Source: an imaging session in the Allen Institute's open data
# The picture that acts like a blank: inhibitory cells in the visual cortex of a mouse in training

Eight natural pictures were flashed at one mouse for an hour. About half of the inhibitory neurons recorded in its primary visual cortex were most active under the same one. Yet that picture was one of the two whose flashes drove the cells least, and the pattern it produced resembled the pattern under an empty screen. The cells that seemed to prefer it may have been let off a brake that the other seven pictures applied.

Stopping to drink did the opposite. Most of these neurons quietened, and one group, commonest near the surface, stayed low for about ten seconds, well after the mouse had resumed running. The inhibitory cells in this patch of cortex thus work on two time scales. They have a fast beat that follows each flash, and a slow level set by what the animal has been seeing and doing.

## The cells and the task

Cortical inhibition comes from several families of neurons. Parvalbumin (PV) cells inhibit the cell bodies of excitatory neurons, and somatostatin (SST) cells inhibit their dendrites. Vasoactive intestinal peptide (VIP) cells mainly inhibit other inhibitory cells, especially SST cells, which inhibit them in return. Neurogliaform cells, common near the surface, spread a slower inhibition. In this four-month-old female mouse, the calcium indicator jGCaMP8s was targeted to all inhibitory families at once. They can be compared side by side, but any family name given to a group below is a guess.

The recording covers 501 cells in a column 400 µm wide, at eight depths from 48 to 323 µm, roughly from layer 1 to the bottom of layer 2/3. Each cell was sampled about 11 times a second. Activity is given as ΔF/F, the percentage by which a cell's fluorescence exceeds its baseline, and differences are given in percentage points. The neuropil, the mesh of labelled fibres around the cells, brightened within about 50 ms of each flash, so the stimulus and imaging clocks agree.

A picture appeared for 250 ms, followed by a 500 ms blank gap, and repeated until another picture replaced it. Licking between 150 and 750 ms after a change earned water. Licking too early postponed the change, as happened on 421 of 680 trials. There were 4,800 flashes and 227 changes, the first five with free water, and at this training stage no flash was omitted. The mouse earned water on only 65 of 222 scored changes. It ran for 83% of the hour, typically at 39 cm/s, and made more than 600 brief stops, most of them to lick.

## Some cells fill the gaps, but most follow the flashes

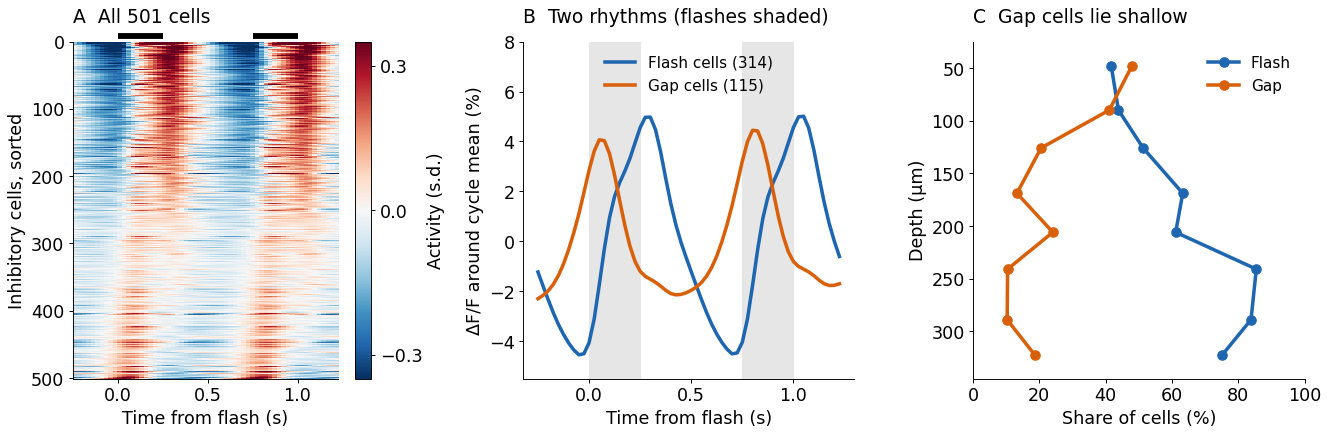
Of the 501 cells, 314 (63%) brightened with the flashes. These "flash cells" rose by a median of 7 points and peaked about 0.3 s after the picture appeared. Another 115 (23%) peaked just after the picture arrived and fell while it was on, and most of them climbed again through the late part of the gap. These are the "gap cells". The remaining 72 did neither reliably. Nearly every member of the two groups kept its sign from the first half hour to the second. They are nonetheless ends of a continuum, and the number of gap cells ranges from under 40 to about 140 depending on which moments of the cycle are compared.

Their proportions changed with depth. Gap cells made up 44% of the cells in the top 100 µm and 13% of those below 220 µm. Flash cells went from 43% to 81%.

Light from the neuropil also blurs the count. Without correction for it, only 19 gap cells visibly fall during the flash. The climb in the gap is firmer: at least half of the gap cells show it even uncorrected, and the neuropil shows it around hardly any of them.

In trained mice viewing familiar pictures, identified VIP cells ramp up between flashes and are suppressed when the picture appears (Garrett et al., 2020, eLife). Many gap cells are therefore probably VIP cells, perhaps joined by neurogliaform cells in layer 1, and many flash cells are probably PV or SST cells. The ramp looks like anticipation, but recovery from suppression would explain it too. With the flashes always arriving on the same beat, this session cannot separate the two.

## One picture lifts most of the population

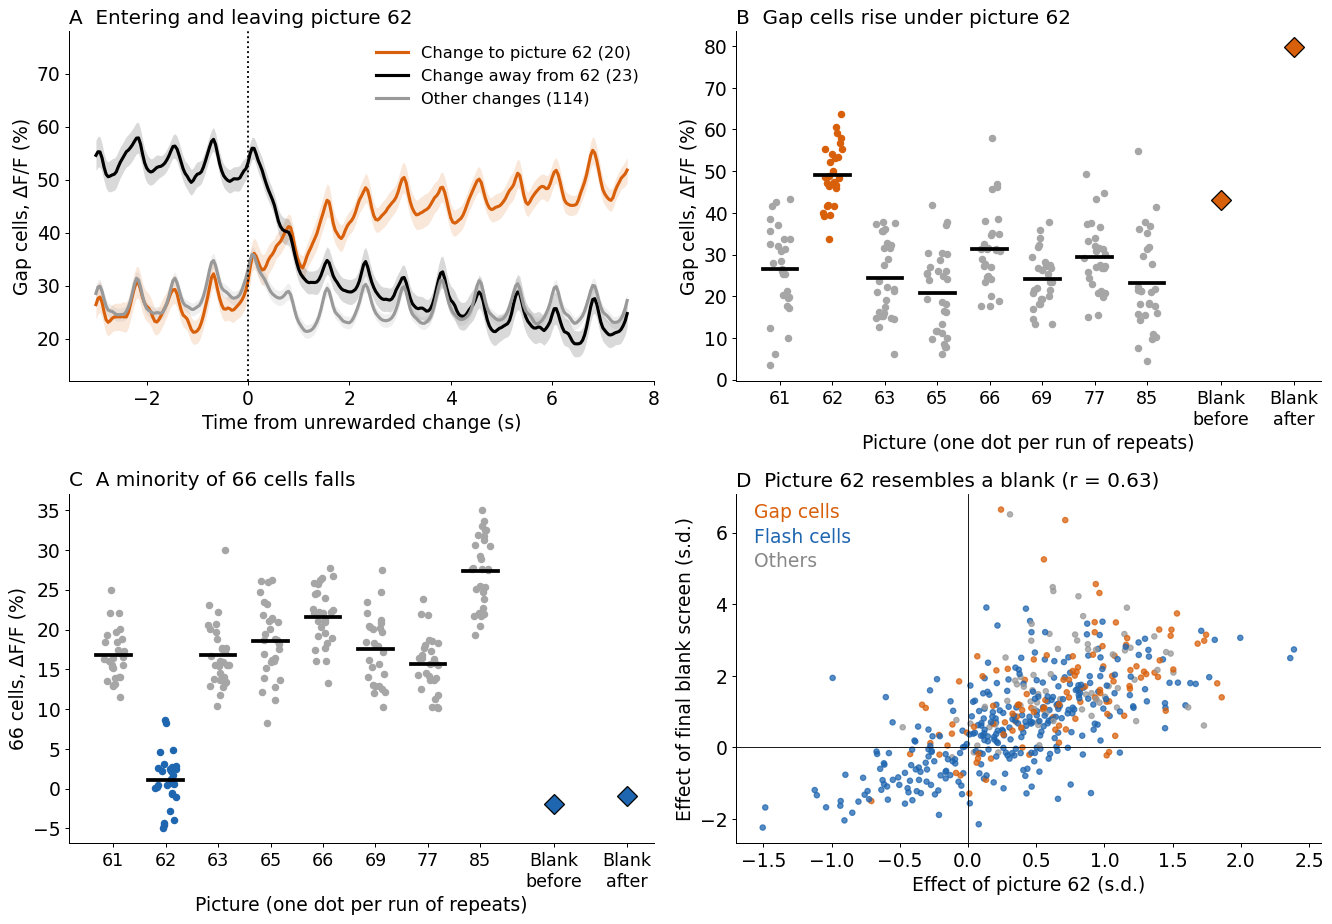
Averaged over flash and gap, 263 cells (52%) were most active under picture 62 of the Allen Institute's set. Because the cells fluctuate together, chance alone would typically put about 150 on one picture. But the same picture won in both halves of the session, with 265 cells and then 244. In all, 306 cells were reliably more active under this picture than under the others. Gap cells nearly doubled their level, to 49% ΔF/F against 21–31% for the other seven pictures. Flash cells rose too, from 15% to 22%.

The picture itself was a weak stimulus. Each of its flashes raised the flash cells by only 5.5 points, equal lowest in the set, where the best pictures gave 10. What grew was the level on which the flashes rode. In gap cells it built up over several repeats and drained away when another picture took over, with a time constant near 1.5 s in both directions, less well determined for the rise.

The screen showed no pictures for about 20 s before and after the task. Gap cells averaged 43% in the first of these periods, sinking as it went on. In the second they stood at 80%, higher than in any equally long stretch of the task. Cell by cell, the effect of picture 62 resembled the effect of the blank screen, with correlations of 0.49 for the first period and 0.63 for the second, partly because both follow the population's ordinary shared fluctuations. No other picture reached 0.1. The likeness is in the slow level only: gap cells still dipped by about 4 points at each flash of picture 62, much as under other pictures.

Running does not explain the lift, since the mouse averaged 35 cm/s under picture 62 and under the rest. Nor does drift, since the picture returned 28 times across the hour and put the gap cells above their usual level every time. Gap cells brightened by 12% in uncorrected fluorescence, against 5% in the neuropil around them.

Other work shows that VIP cells favour low contrast and are suppressed by high contrast, while SST cells have the complementary preference (Millman et al., 2020, eLife). A reasonable guess is that picture 62 has little contrast in the part of the visual field that this column serves. The pictures were not available to check this. If the guess is right, another patch of cortex could have a different "blank" picture, and a cell's most active picture may simply be the one that suppresses it least.

## A minority goes the other way

Sixty-six cells (13%) fell under picture 62. They averaged 19% ΔF/F under the other pictures and 1% under this one, although its flashes still drew about half their usual response. They were about as low under the blank screen. Sixty of them were flash cells. They occurred at every depth, making up 23% of the cells at the two greatest depths and 10% of those above. The effect held on fresh trials: of 56 such cells identified in the first half hour, 54 fell again in the second. Its size is less certain, because it depends on the neuropil correction, as does the low level under the blank. Uncorrected, 52 of the 66 still dimmed under picture 62, 29 of them reliably, while their surroundings brightened.

These cells behave as SST cells might if they gathered the excitation evoked by strong pictures and used it to hold other interneurons down. Picture 85 fits the idea. Its flashes raised the average flash cell as little as those of picture 62, but it kept this minority at its highest level, 27%, and the gap cells stayed low. So a small flash response is not enough to release the majority.

The minority was picked out by its fall under picture 62, however, and two independent results go against a simple seesaw. Across the other seven pictures, the levels of the minority and the gap cells were unrelated (correlation −0.15). And from flash to flash, with picture and running accounted for, the two groups rose and fell weakly together (+0.21). Shared input could mask mutual inhibition, but the session does not show that one group inhibits the other.

## The cells dip with licking, and gap cells stay low after water

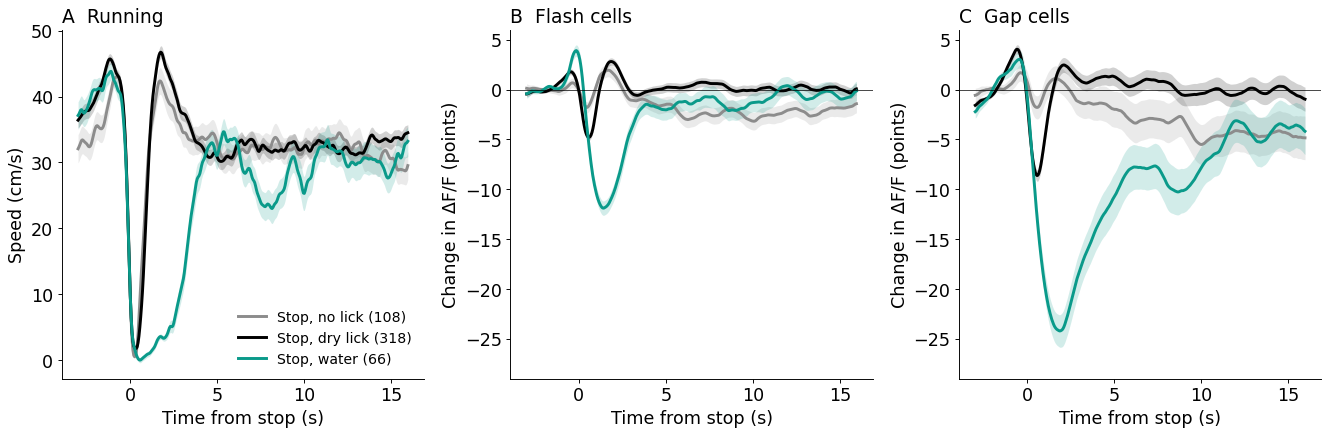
Running is known to raise activity in VIP, SST and PV cells during visual stimulation (Pakan et al., 2016, eLife), so stopping should lower it. Unrewarded stops lasted a median of 0.75 s, and just afterwards 316 cells were lower and 97 higher. But it mattered what the mouse did while stopped. The population fell by 6.3 points when a short stop included a dry lick and by only 1.3 when it did not. A difference of 4 points remained after allowing for speed and the length of the stop. Part of what looks like a running signal therefore belongs to licking, or to something that accompanies it.

Water brought a much deeper fall, along with sustained licking and a longer stop, about 3 s, from which its effect cannot be separated. Between 1 and 2.5 s after delivery, the population dropped from 21% to 6% ΔF/F. In all, 349 cells fell and 54 rose. Only 2 of the 115 gap cells rose.

The two groups then parted. The average flash cell recovered as running resumed, while gap cells lagged behind. At comparable running speeds, gap cells stood at 23% from 5 to 10 s after water, 28% from 10 to 15 s, and 32% once half a minute had passed. Flash cells averaged 16% throughout, although individual ones shifted in both directions. The late deficit held in roughly half of the gap cells after accounting for running, licking and the picture, and it was barely present in the surrounding neuropil. The cells that picture 62 lifted most tended to have the largest late deficit (correlation −0.48), so the two influences may act on a shared slow level.

Only about half of that deficit belongs to the water. Gap cells also sank a few points after unrewarded changes, and after stops without a lick. Compared with changes that the mouse answered too late to be rewarded, water left them 4 points lower at 6 to 12 s, and little difference remained after that.

The direction is unexpected. During early learning of an auditory task, reward rapidly activates most VIP cells across the cortex (Szadai et al., 2022, eLife). The most VIP-like cells here showed no such burst on average. Either they are other cells, or the state of the animal matters: for a mouse that is already sprinting, drinking may be the calmest moment of the task. A lingering fall in an arousal signal such as acetylcholine would fit. That is a guess, and no pupil record was available to test it.

The very first moments of a stop are less trustworthy. Seventeen cells appeared to be visible at two depths, and their two signals often disagreed in sign during the first 0.4 s, so braking may shift the brain through the focal plane. They agreed in at least 13 cases later in the stop, after water and for picture 62. The slow effects are thus unlikely to be movement, though some of the cells that rise at stops may owe their rise to it.

## The cells register the changes that the mouse misses

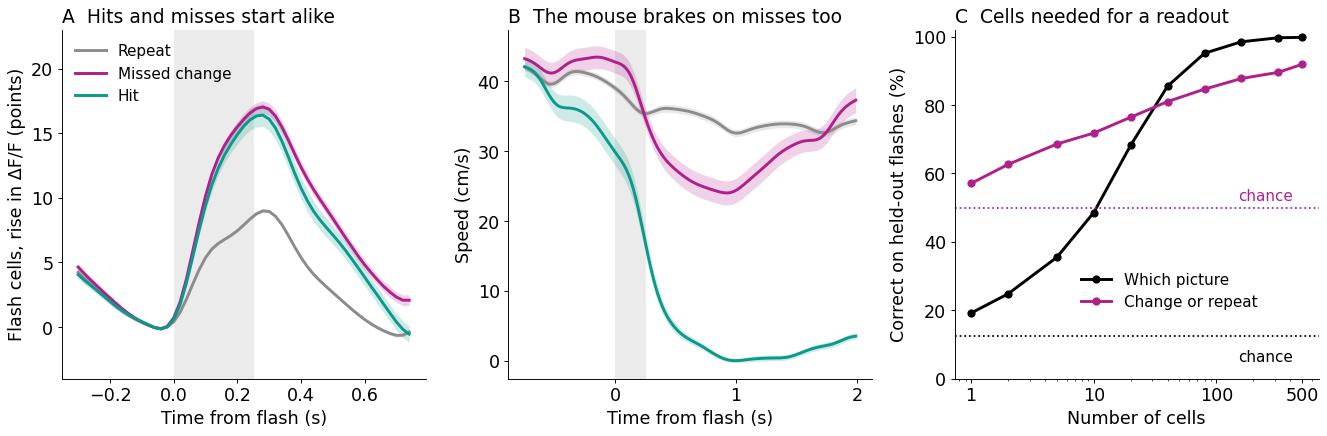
A new picture raised the flash cells by 14.9 points, against 8.4 for the preceding repeat, and 215 of the 314 showed this enhancement individually. It lasted for one flash. When the mouse ran on undisturbed, the second showing of the new picture already drew the ordinary response. The probable mechanism is adaptation: inputs used by the old picture have weakened, and the new picture arrives through fresh ones.

This signal was indifferent to the outcome. Flash cells rose by 14.3 points on hits and 15.0 on misses, a difference within noise. From the first 0.3 s of a flash, the whole population identified 83% of hits and 86% of misses as changes, while wrongly flagging 1.6% of repeats. It also identified 84% of the 43 changes after which the mouse neither slowed nor licked, so movement did not create the signal. Changes away from picture 62 gave the largest response, 18 points, but no better performance: 5 hits in 28.

By its licks alone, the mouse seemed barely to know the task. It licked in time for 29% of changes and 14% of comparable repeats, and for 11 of the 32 sham changes that the task itself scored. Its legs showed more. Braking began about 0.2 s after a change. When running, the mouse at least halved its speed on 48% of its misses, against 13% of repeats without a lick. It licked almost only when nearly stationary, and stopping took time. Above 50 cm/s it scored on 10% of changes, against 38% at lower speeds, and its first lick came at a median of 0.97 s instead of 0.65 s, beyond the deadline.

Part of that advantage came from stops already under way. On hits the mouse had slowed, on average, from 42 to 30 cm/s before the new picture appeared, so some hits were probably lucky guesses. Sorted by its speed a second earlier, it scored on 20% of changes when fast and 34% when slower.

About a third of the misses were followed by a lick within the next 0.75 s, twice the rate after repeats, and many of these look like failures to stop in time. The change had reached the inhibitory cells of visual cortex at full strength, and the outcome was probably settled further downstream. Fast running may also mark periods of low interest in water, which these data cannot exclude.

## Almost no cell is silent, and a few dozen identify the picture

Only 2 of the 501 cells showed neither a response to the flash nor a dependence on the picture. Of the 72 cells without a reliable rise or fall at the flash, 70 still depended on which picture was repeating, mostly through their slow level. A test of flash responses alone would have called them unresponsive. The neuropil depended on the picture too, but 95% of cells kept a dependence beyond that of their surroundings. Cells that never became active may have gone undetected, so this describes the visible population.

Activity was dense. The median flash cell responded to seven of the eight pictures, although it rose on only 66% of individual repeats. On a sparseness scale where 0 means equal responses to all pictures and 1 means a response to only one, the median flash cell scored 0.19. Large calcium transients, standing five times above the noise, came about twice a minute in the median cell, with a height near 80% ΔF/F and a width of 1.5 s. They are probably bursts or spells of fast firing on top of continuous activity. A single shared fluctuation carried 22% of the flash-to-flash variance and moved 91% of cells in the same direction.

Broad tuning still left plenty of information. On held-out repeats, one randomly chosen cell identified the picture 19% of the time, where chance is 12.5%. Ten cells reached 49%, 40 reached 86%, 80 reached 95%, and the full population 99.8%. Forty flash cells scored 91%, 40 gap cells 75%, and 40 patches of neuropil 61%. Leaving out picture 62 made little difference. Much of this information outlasted the flash, partly because calcium signals linger: the last quarter second of the gap alone gave 78% with 40 cells. Telling a change from a repeat improved more slowly, from 81% with 40 cells to 92% with all of them, where chance is 50%. Twenty cells accounted for half the variance in running speed, though brain movement may contribute to that figure.

Each inhibitory cell probably pools a somewhat different set of excitatory neighbours and inherits a slight bias from them. Together those biases give every picture its own pattern of inhibition. What that pattern does to the excitatory cells, which were not labelled here, remains open, as does whether the slow effects of picture 62 and of water would recur in another mouse.

